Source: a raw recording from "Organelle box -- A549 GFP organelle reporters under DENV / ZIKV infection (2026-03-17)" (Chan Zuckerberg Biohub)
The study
Live A549 human lung adenocarcinoma cells, each well carrying one GFP-tagged organelle marker, were imaged in 3D every 6 h on a spinning-disk confocal, in two uninfected wells and in wells given Dengue or Zika virus. The collection allows organelle markers and label-free appearance to be compared between conditions.

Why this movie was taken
It is one field of uninfected control well A3, one of 18 uninfected fields (wells A3 and B3) with this marker; nobody chose it for what it shows. Left panel: GFP-tagged ACTB, a marker for the actin cytoskeleton, as the archive's maximum projection, which may not span the cells' whole depth; gamma 0.7, fixed contrast, brightest parts can saturate. Right panel: label-free phase of the same field, one plane, reconstructed from brightfield. 0.353 µm per pixel. Five frames, at 0, 6, 12, 18 and 24 h after the first frame; virus was added to the infected wells a few hours before filming began. Cells can move, divide or detach unseen between frames. Bleaching, drift and focus are uncorrected. Fields of one well may overlap and are not independent replicates.

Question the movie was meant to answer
Without virus, what do the ACTB signal and the cells' shape, number and arrangement look like over 24 h, as a baseline for the infected wells?

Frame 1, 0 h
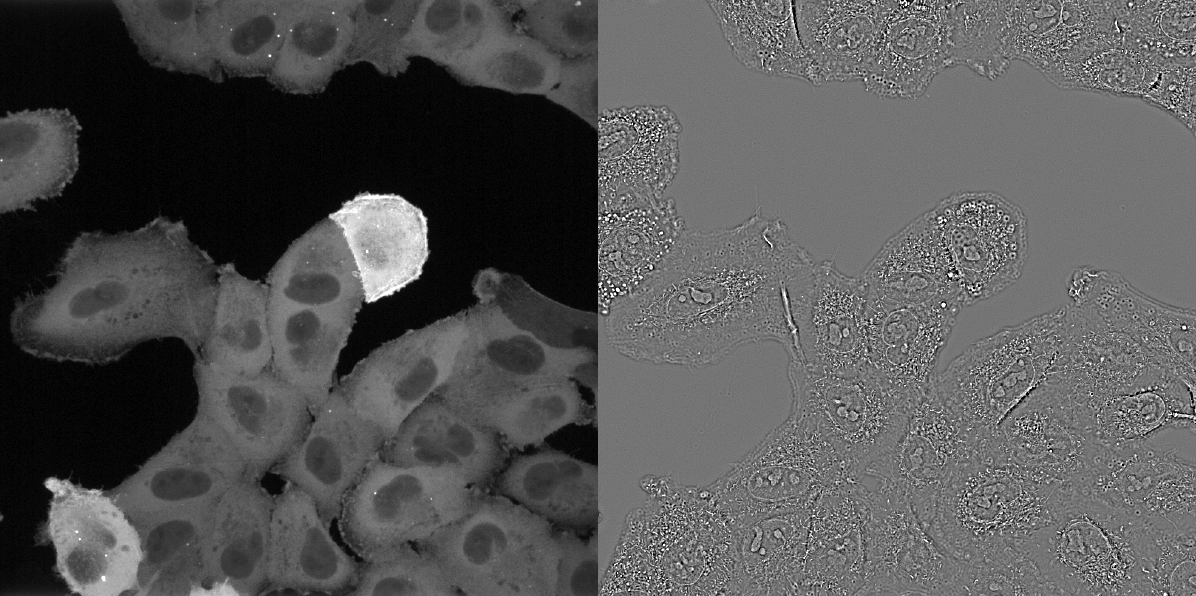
These are A549 cells, an epithelial-like lung carcinoma line, carrying GFP-tagged β-actin. Actin cycles between soluble monomers and filaments: polymerisation pushes out lamellipodia and filopodia at free edges, while myosin-loaded filaments contract the cortex and hold tension at cell contacts. The GFP reports monomer and filament together, so a diffuse glow is expected alongside any filament structure. These cells received no virus, so the next 24 h should show how much migration, division and actin remodelling occur anyway.

The culture is now subconfluent, with about a third of the field bare, and looks healthy: spread cells sit in cohesive islands, with no obvious rounded mitotic or dying cells. ACTB fills the cytoplasm and is lower in nuclei, as expected because exportin-6 actively returns actin to the cytoplasm [PMC6694222]; few thick stress fibres stand out. Small dark holes in the cytoplasm are probably vesicles or droplets that exclude actin. Filaments are clearest at free margins, where the broad cell reaching into the gap bears fine spikes and a ruffled rim; whether these spikes are filopodia or retraction fibres cannot be told from one frame. A few cells carry far more ACTB than their neighbours. Two granular cells, one at the field's edge and one in its lower corner, show almost none, probably reflecting uneven expression of the tag, so an ACTB-dark area is not always bare substrate.

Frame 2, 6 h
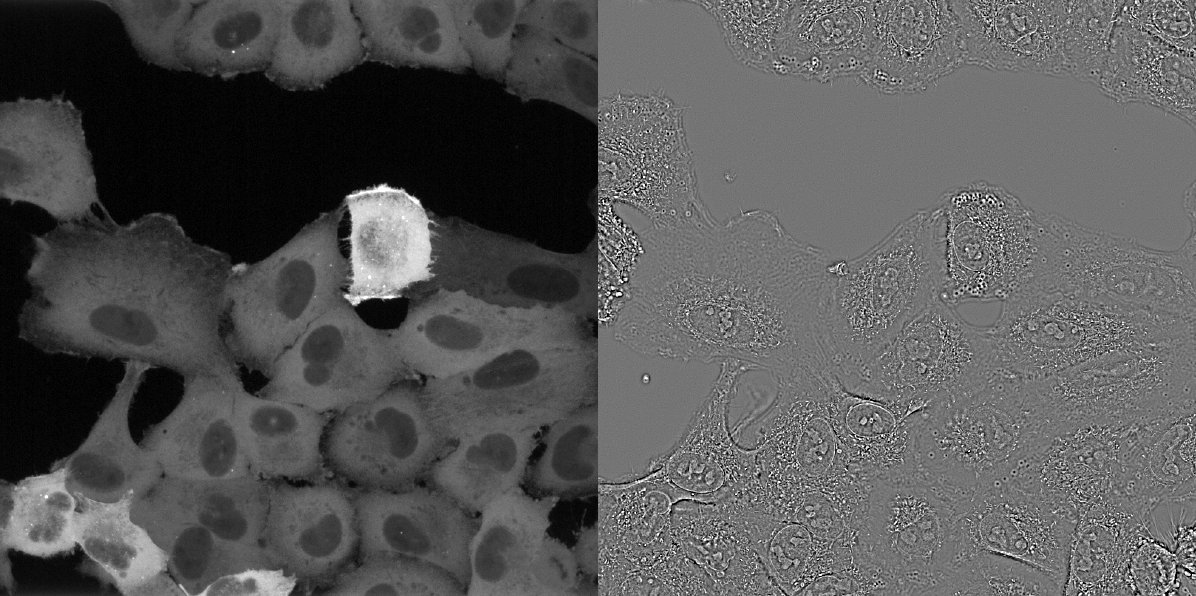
The islands are closing up their gaps by spreading and making new contacts, while tension pulls on the cells already joined. The broad cell has enlarged its footprint by roughly 30%, spreading into open substrate behind a ruffled, ACTB-marked rim, probably driven by branched-actin polymerisation, and its vesicle-like holes are now less evident. A cell from the island below reaches its underside by a narrow arm, enclosing an ACTB-free space that is probably bare, though the label-free image shows a faint fold in it; the smooth, inward-curved edges suggest actomyosin tension. The arm could be a protrusion that crossed the gap or the remains of a wider contact made between frames.

A small cell in the lower right of the island is already dividing: it has no nuclear shadow, and a curved, actin-poor bar about 8 µm long crosses it, most likely a metaphase plate seen edge-on. It is compact, about 17 µm wide, with a steep border and fine straight fibres left on the substrate beside it, as expected when a cell rounds up for mitosis.

The ACTB-rich cell at the island's tip has changed from rounded to nearly square, with dense ACTB bands along two opposite edges and a slit beside its former neighbour, which fits a contractile cell under tension. A dim cell, probably the one that lay farther along the margin, now meets its opposite flank. The spikes there could be retraction fibres or filopodia.

Two ACTB-rich cells occupy the lower corner where one was clear before; division or immigration could explain this. No obvious death is visible.

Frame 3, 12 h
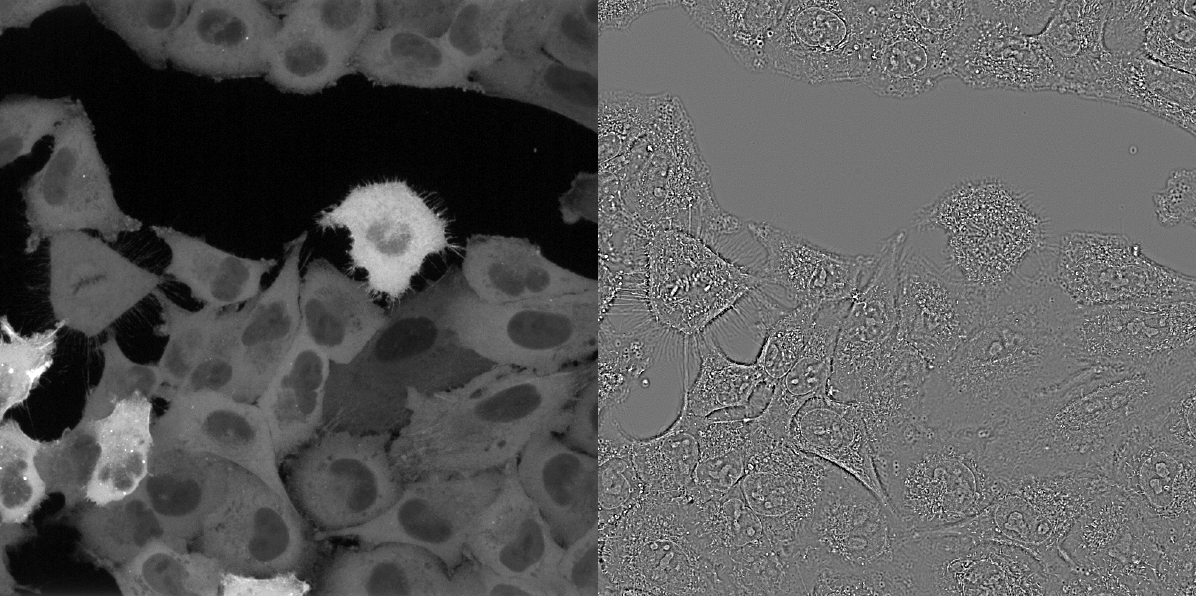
A second cell has reached metaphase, this one at the margin of the gap, while interphase nuclei now fill the site of the earlier dividing cell. It has lost its nuclear shadow, and a narrow, actin-poor bar about 12 µm long crosses its middle, most likely chromosomes aligned on a metaphase plate seen edge-on. ACTB now fills the rest of the cell evenly, as expected once the nuclear envelope breaks down and cytoplasm mixes with nucleoplasm.

It is probably the broad cell seen earlier, since it occupies that site, although the 6 h gap leaves identity uncertain. If so, its footprint has shrunk to about a quarter, yet it remains angular rather than fully round and much wider than the first metaphase cell. The fine threads around it are probably retraction fibres, which in other adherent cells tether the mitotic cell and guide respreading [PMC7614879]. Its withdrawal would explain the lost arm contact and the new gaps beside it, so closure is locally reversed even though bare substrate in the whole field still falls, from about 26% to 21%. The dark area on its other side is partly an ACTB-poor cell, not a gap.

The ACTB-rich cell at the tip has lost its square shape and its dense edge bands, pulled back from its neighbours and now bristles with spikes; its nuclear shadow persists. The ACTB-rich cells in the lower corner have spread apart, showing active rearrangement without virus.

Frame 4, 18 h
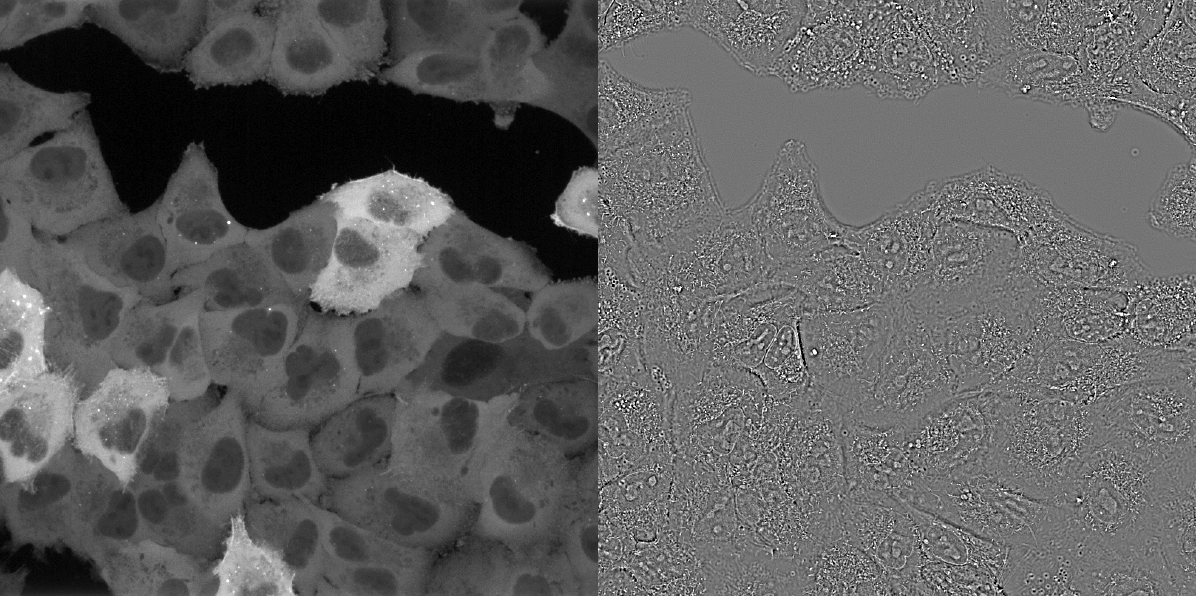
The lower island has sealed into a nearly continuous sheet: cells now occupy the internal gaps around the mitotic cell, leaving only small slits. The metaphase cell and its fringe of fibres are gone and interphase nuclei fill that area, so it probably finished dividing and its daughters respread. The daughters cannot be picked out after 6 h, and neighbours moving in must also have contributed.

The ACTB-rich cell at the tip is now two equally ACTB-rich cells pressed together, each with its own nucleus and an ACTB level close to that of the single cell. Division is the likeliest explanation, since the tag level would be inherited, although no mitosis was caught. Their outer edge has lost its long spikes and joined the island's front.

The large gap has lost about a quarter of its area but stays open. The clearest advance is a pointed cell that now projects roughly 35 µm beyond the earlier margin and lies about 19 µm from the opposite island; elsewhere along the front the gain is smaller. Smooth, inward-curved margins flank it, suggesting contractile tension between attachment points, though no distinct actin cable is visible. Growth and closure continue without virus.

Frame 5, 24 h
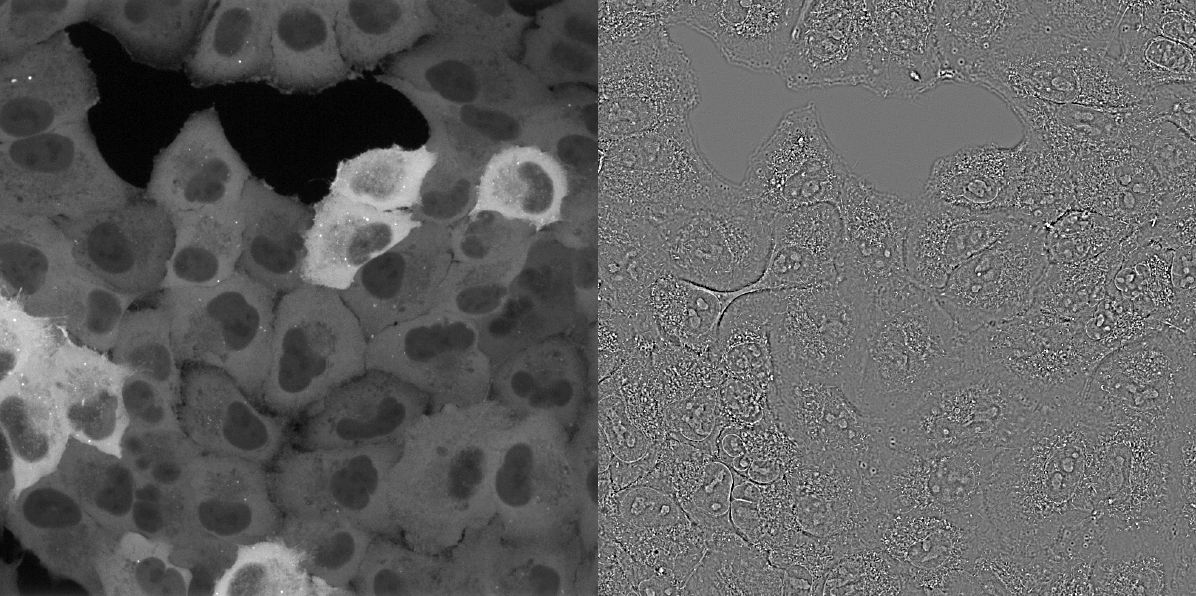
The two islands have merged, and bare substrate has dropped from about 15% to 6% of the field. Cells from both sides now meet along the right of the former channel and its far left end is filled, leaving an enclosed pocket less than half its earlier area. An ACTB-rich cell, probably the one that had been at the gap's right edge, is now surrounded by neighbours. The pointed cell has come within about 7 µm of the opposite front and may soon split the pocket. Crawling, spreading and perhaps unseen divisions could all contribute; the remaining margins bear short spikes and curved edges but no distinct actin cable, so a purse-string mechanism has no clear support.

The paired ACTB-rich cells remain together, though a slit has opened along part of their contact, and a dim cell now separates them from the third. ACTB stays largely diffuse and uneven between cells. The uninfected baseline is therefore a crowding, rearranging sheet, without obvious widespread death or actin collapse.

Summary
A549 cells keep an epithelial-like sheet by balancing actin-driven spreading against contractile tension while dividing. At 0 h they form subconfluent islands. By 6 h the broad cell has spread behind a ruffled ACTB rim and met neighbours, and a compact cell inside the lower island is in metaphase. By 12 h a cell at the broad cell's site, probably the same one, is also in metaphase: it has lost its nuclear shadow and pulled in its margins, leaving retraction-like fibres and new gaps beside it. By 18 h interphase cells occupy that area and the lower island is almost sealed. The ACTB-rich tip cell, which lost its dense edge bands and bristled with spikes at 12 h, has become an equally ACTB-rich pair, probably by division. By 24 h the lower and upper islands have joined, enclosing a shrinking pocket. Crawling, spreading and proliferation probably all contribute, but 6 h sampling cannot separate them. Smooth curved margins suggest tension, without visible evidence of a multicellular actin purse string.

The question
This movie answers it partly. Without virus, ACTB stays mostly diffuse in the cytoplasm and low in interphase nuclei, with spikes and ruffles at free edges, few prominent stress fibres and large differences between cells, including some with almost no tag (all frames). Its median level in tagged cells stays within about 6%. Cells change from islands to a crowded sheet: bare substrate falls steadily, about 34, 26, 21, 15 and 6% of the field, and two other uninfected fields, one in the other well, also fill in. Visible nuclei rise, by a rough eye count including those cut by the field's edge, from just over 30 to the mid-50s; division and immigration both may contribute. Mitosis changes shape and actin locally (6 and 12 h), so single altered cells need not indicate infection. No widespread death or actin collapse is visible. One field cannot give variability, division rates or a virus effect, and fine filaments may be lost in the projection.

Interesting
1. The two metaphase cells differ: the one at 6 h is compact, about 17 µm wide, while the one at 12 h is angular, more than 30 µm across and fringed with fibres. The second may round incompletely because adhesions persist, or be caught before full rounding. Metaphase is likely in both; the cause of the difference is uncertain. Minute-scale imaging with DNA and focal-adhesion markers would test this.

2. High ACTB appears to persist through division: the tip cell becomes a matched pair at 18 h that stays together at 24 h. This suggests heritable tag expression, with moderate confidence. GFP-actin fusions have been reported to alter spreading, migration and adhesion in other cells [PMC3151273]; whether high ACTB alters spreading or spikes here is unknown. Lineage tracking, sorting by GFP level and measuring total actin would test both.

3. Several nuclear shadows are lobed, and small separate shadows cluster in the lower left of the sheet at 18 and 24 h. At 24 h several have a smooth envelope-like outline and nucleolus-like bodies in the label-free image, so they are probably nuclear rather than vacuoles; faulty division leaving multiple nuclei or micronuclei is possible, though overlapping nuclei of separate cells are not excluded. Confidence is moderate that they are nuclear and low for the cause. Similar clusters appear in another uninfected field, so such shapes arise without virus. DNA and lamin staining with full 3D stacks, plus membrane labelling, would distinguish the causes.

